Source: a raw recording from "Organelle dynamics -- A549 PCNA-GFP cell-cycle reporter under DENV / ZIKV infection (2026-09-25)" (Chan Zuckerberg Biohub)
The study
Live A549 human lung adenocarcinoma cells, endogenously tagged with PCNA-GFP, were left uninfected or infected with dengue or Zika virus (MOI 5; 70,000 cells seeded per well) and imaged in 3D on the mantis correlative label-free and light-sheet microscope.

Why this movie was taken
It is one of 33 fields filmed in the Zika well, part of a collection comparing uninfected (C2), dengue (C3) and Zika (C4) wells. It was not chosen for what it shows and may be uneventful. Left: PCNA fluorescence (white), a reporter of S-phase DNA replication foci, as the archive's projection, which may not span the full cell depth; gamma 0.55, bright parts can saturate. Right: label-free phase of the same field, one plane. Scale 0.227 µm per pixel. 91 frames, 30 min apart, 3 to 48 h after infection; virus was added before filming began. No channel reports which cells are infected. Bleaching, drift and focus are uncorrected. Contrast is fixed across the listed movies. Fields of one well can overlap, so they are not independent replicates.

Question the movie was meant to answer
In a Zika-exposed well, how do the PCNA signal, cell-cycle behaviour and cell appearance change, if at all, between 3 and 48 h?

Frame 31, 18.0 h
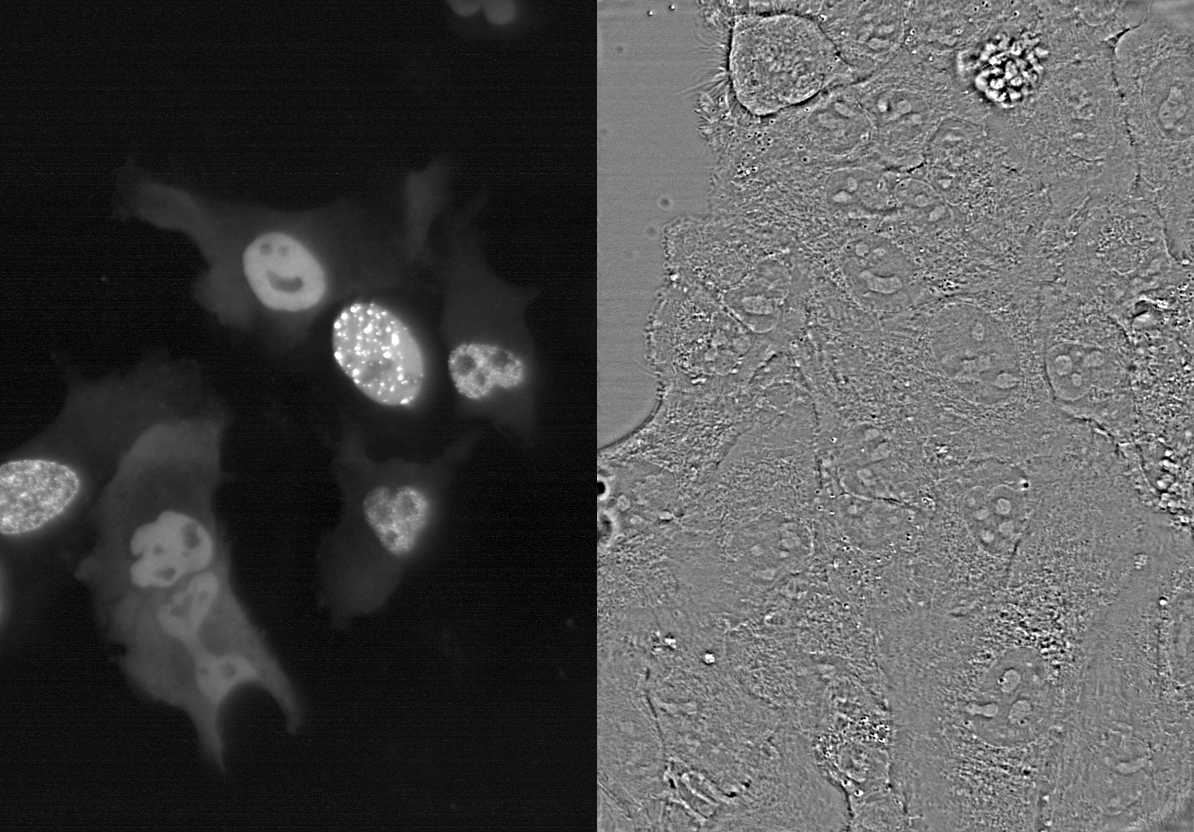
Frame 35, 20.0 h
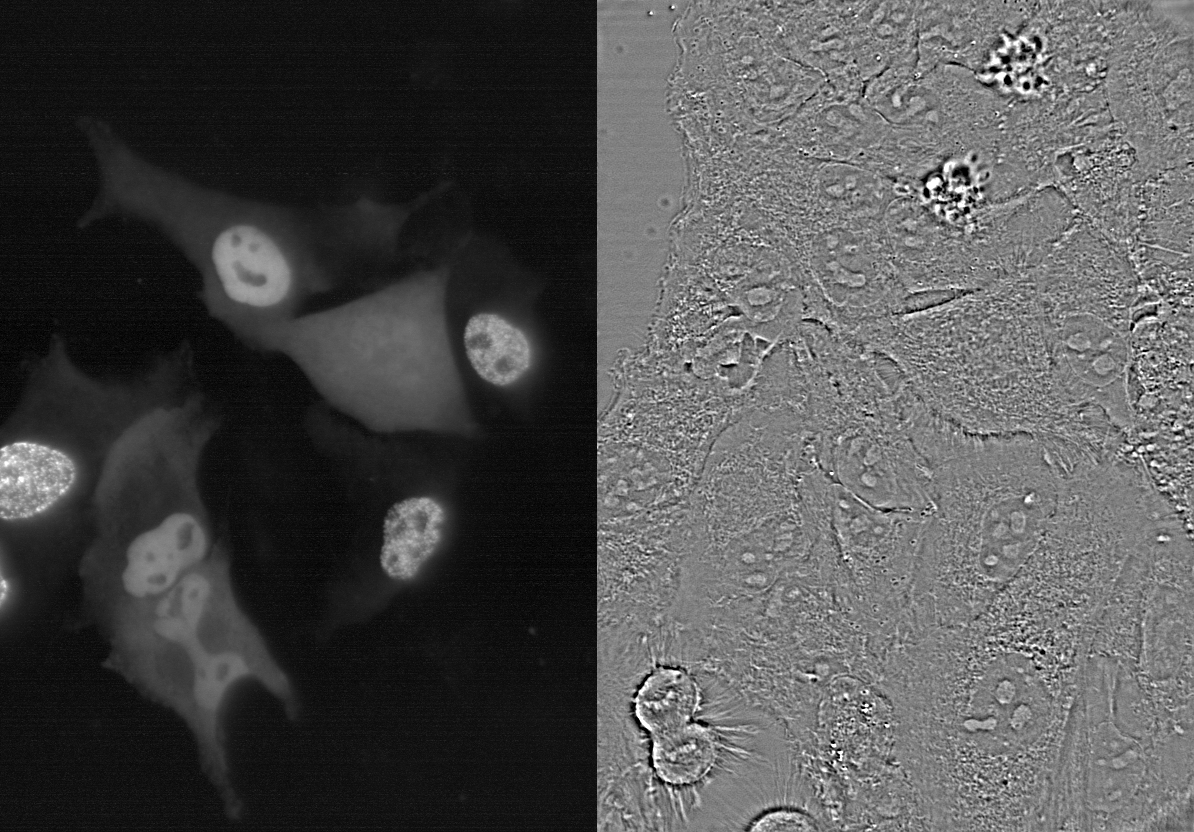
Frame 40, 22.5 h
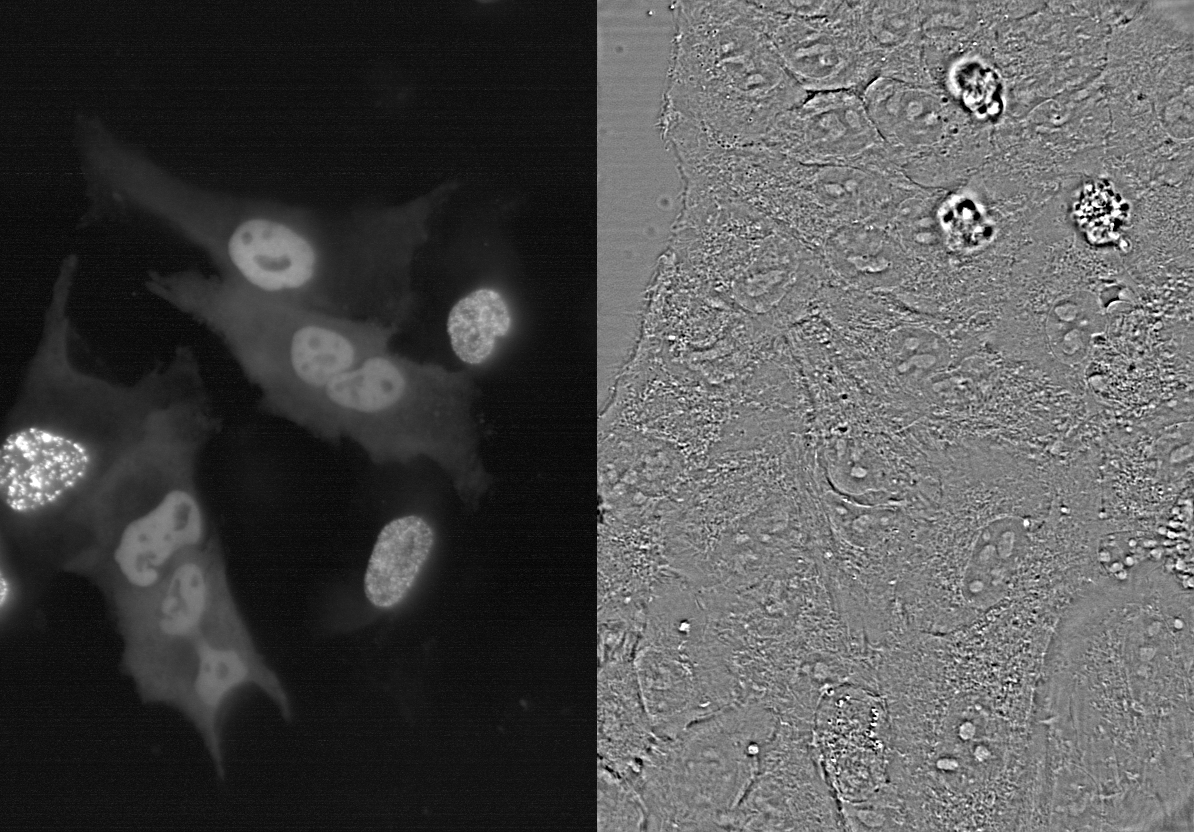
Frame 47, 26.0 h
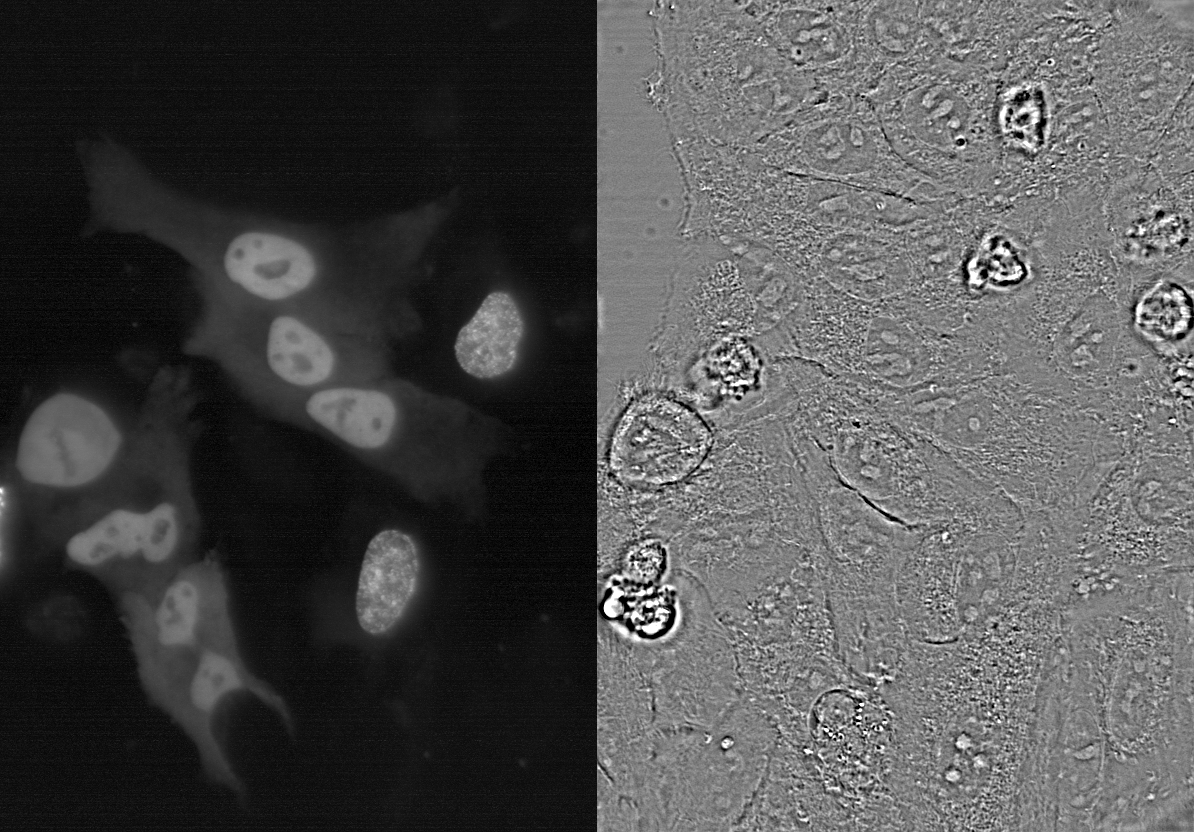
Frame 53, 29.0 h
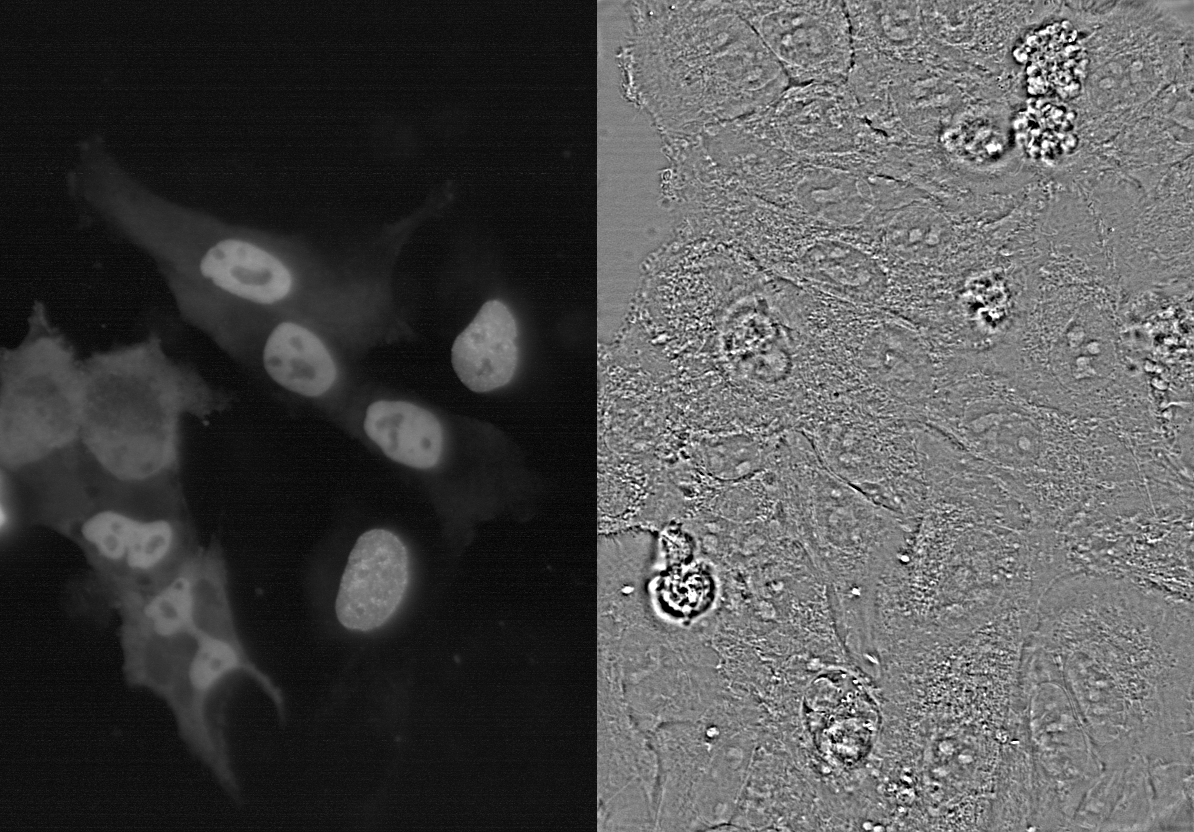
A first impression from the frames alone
Large round PCNA-poor compartments sit against nuclei and bend them into caps and crescents. Seen: soluble PCNA is excluded from rounded zones almost as large as a nucleus. The zone is clear in the dumbbell's hollow from about 20 h, in a 27 h daughter by 28.5 h (about 1.5 h after birth), and beside the lobed and field-edge nuclei from about 36 h. Each adjoining nucleus is concave toward its zone. In the 27 h daughter the zone takes the cell centre, the nucleus is a flattened cap, and phase shows granular content rather than an empty vacuole. Known: Zika remodels ER into juxtanuclear replication compartments. Inference: a viral or ER/Golgi compartment may become stiff or crowded enough to deform nuclei, and it may survive mitosis or regroup within 1-2 h of it. A swollen centrosomal Golgi/lysosome cluster is the main alternative. Soluble PCNA might then serve as a negative stain for infection in a movie without an infection marker.

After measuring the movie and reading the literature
Dark bodies beside bent nuclei in Zika-exposed cells
In nine tagged lung cells from three fields of one Zika-exposed well, a patch beside the nucleus holds less of a fluorescent cell protein and the nucleus usually curves around it, which resembles the already published Zika virus factory, but no virus marker was filmed and fainter patches occur in uninfected cells.

Not tested, and decisive: viral or ER markers, a z-stack, and blind counting across replicate wells. The automatic comparisons that were run did not separate Zika from uninfected wells.

What is seen: nine tagged cells in three Zika fields have a region beside the nucleus with reduced PCNA, usually with a nucleus concave towards it. In the main movie there are three clear cells and one weak. The dumbbell's hollow holds the zone from about 17-20 h to 37.5 h. The lobed cell has a small zone by 15.5-17.5 h and a large one by 36 h. One daughter of the 27 h division shows a distinct dark centre at 28.5 h and a cap-like nucleus by 29 h. Zone-to-rim ratio falls from 0.78 to about 0.5 in that daughter and from 0.54 to 0.38 in the lobed cell. Fields 0355 and 0221 each add three cells.

What counts against a Zika-specific reading: at least five other tagged cells in the main movie have no obvious zone. Uninfected field 0105 has dim juxtanuclear areas beside concave or lobed nuclei at 43.5-48 h, some soon after division, with ratios of 0.55-0.90 against 0.32-0.83 in the Zika well. Uninfected 0045 had no clear case and dengue was equivocal. Ratios were taken at hand-picked points and are biased towards a dip. The zones of the Zika cells look sharper and larger, but that is by eye.

Projection could contribute. It mixes signal from above and below, so PCNA is never seen to be absent, and an overlying or underlying untagged cell or a thin region could look dark. A zone that stays in the same nuclear hollow for about 17 h argues against this for the dumbbell, but cannot exclude it elsewhere. Bleaching would dim zone and rim alike.

The likeliest explanation, about 65%, is the known Zika viroplasm. PMC8699624 reports it beside the nucleus, mature in 79% of infected cells at 24 h, with a typically concave bean-like nucleus. PMC10754076 shows its growth in live cells, and PMC13288479 its one-sided clustering in A549. The bending of nuclei is therefore already in print. Here, cause is untested: the dumbbell was lobed by 11.5 h, before its zone was visible, and uninfected daughters are also lobed.

What could be new is small: PCNA exclusion as a live negative stain, and a zone within 1.5-2 h of mitosis in one daughter and one further cell. Two daughters of another division show none on the sheet, and uninfected daughters show faint areas. I put that reading at 0.18.

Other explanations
1. Normal or enlarged centrosomal Golgi/ER region, possibly most visible after division. For: uninfected 0105, overlapping depth. Against: fainter and blurred by eye, no large rounded body. About 20% as the whole explanation.
2. Untagged cell or debris above or below, or local thinning of the cell. For: projected data without depth; dead round bodies drift over the group in phase, one over it at frames 62-70. Against: the dumbbell zone stays in its hollow for about 17 h, and similar zones recur in several cells. About 10%; individual late frames could be affected.
3. For the nuclear shape only: lobing first, from division, with organelles filling the hollow later. For: uninfected cells make lobed and dumbbell nuclei after division, and the main dumbbell was lobed by 11.5 h. Against: in 0355 a lower nucleus goes from bean to cap over hours beside a zone.
4. Empty vacuoles: small clear ones appear at main frame 60, separate from the large zones; unlikely, under 5%.

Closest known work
Nearest: PMC8699624 (opened; targeted passages). Same: Zika viroplasm beside the nucleus, 23% of infected cells at 12 h and 79% at 24 h, toroidal or spherical, nucleus 'typically distorted into a concave bean-like shape'; dengue also makes it, apparently more slowly. It reports the few mitoses seen as normal. Differs: SNB19 astrocytoma, ER and viral markers, mostly fixed; the passages read mention no exclusion of a soluble protein and no following of a compartment through division.

PMC10754076 (opened): perinuclear compartments of 50-300 square micrometres, over 80% of infected cells at 32 h, live tagged ER, also dengue. Matched passages do not mention nuclear bending or inheritance.

PMC13288479 (opened): in A549, West Nile and Zika replication vesicles cluster on one side of the nucleus at the microtubule-organising centre. No hit for deform, indent, concav or kidney.

PMC13517270 (opened): NS3 alone builds a similar compartment. No hit for nuclear deformation terms.

PMC8435300 and PMC12968617: abstracts only.

Left as new: only soluble PCNA as a live negative stain, and its early appearance after division; both untested here.

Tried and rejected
- Closed-basin detector: 29 hits in main, 3 each in Zika 0355 and 0221, 7 in uninfected 0105, 1 in 0045, 11 in dengue. It does not favour Zika outside the main movie; it also caught gaps between cells and missed obvious zones.
- Otsu-based ratios misassigned classes. Fixed-reference ratios gave values above 1 for several visible zones (for example dumbbell 2.75 and daughter 2.41) as well as for some control areas, because references fell on thin edges or other regions.
- Blind ray scan: main 250 hits, 0355 126, 0221 145, 0105 179, 0045 83, dengue 231. Montage mostly gaps, nucleoli and noise. It failed as a detector, so it is not evidence of equal frequency, but no blind measurement supports enrichment.
- Phase texture: zone and cytoplasm overlap.
- Concave or lobed nucleus alone as a Zika sign: rejected.

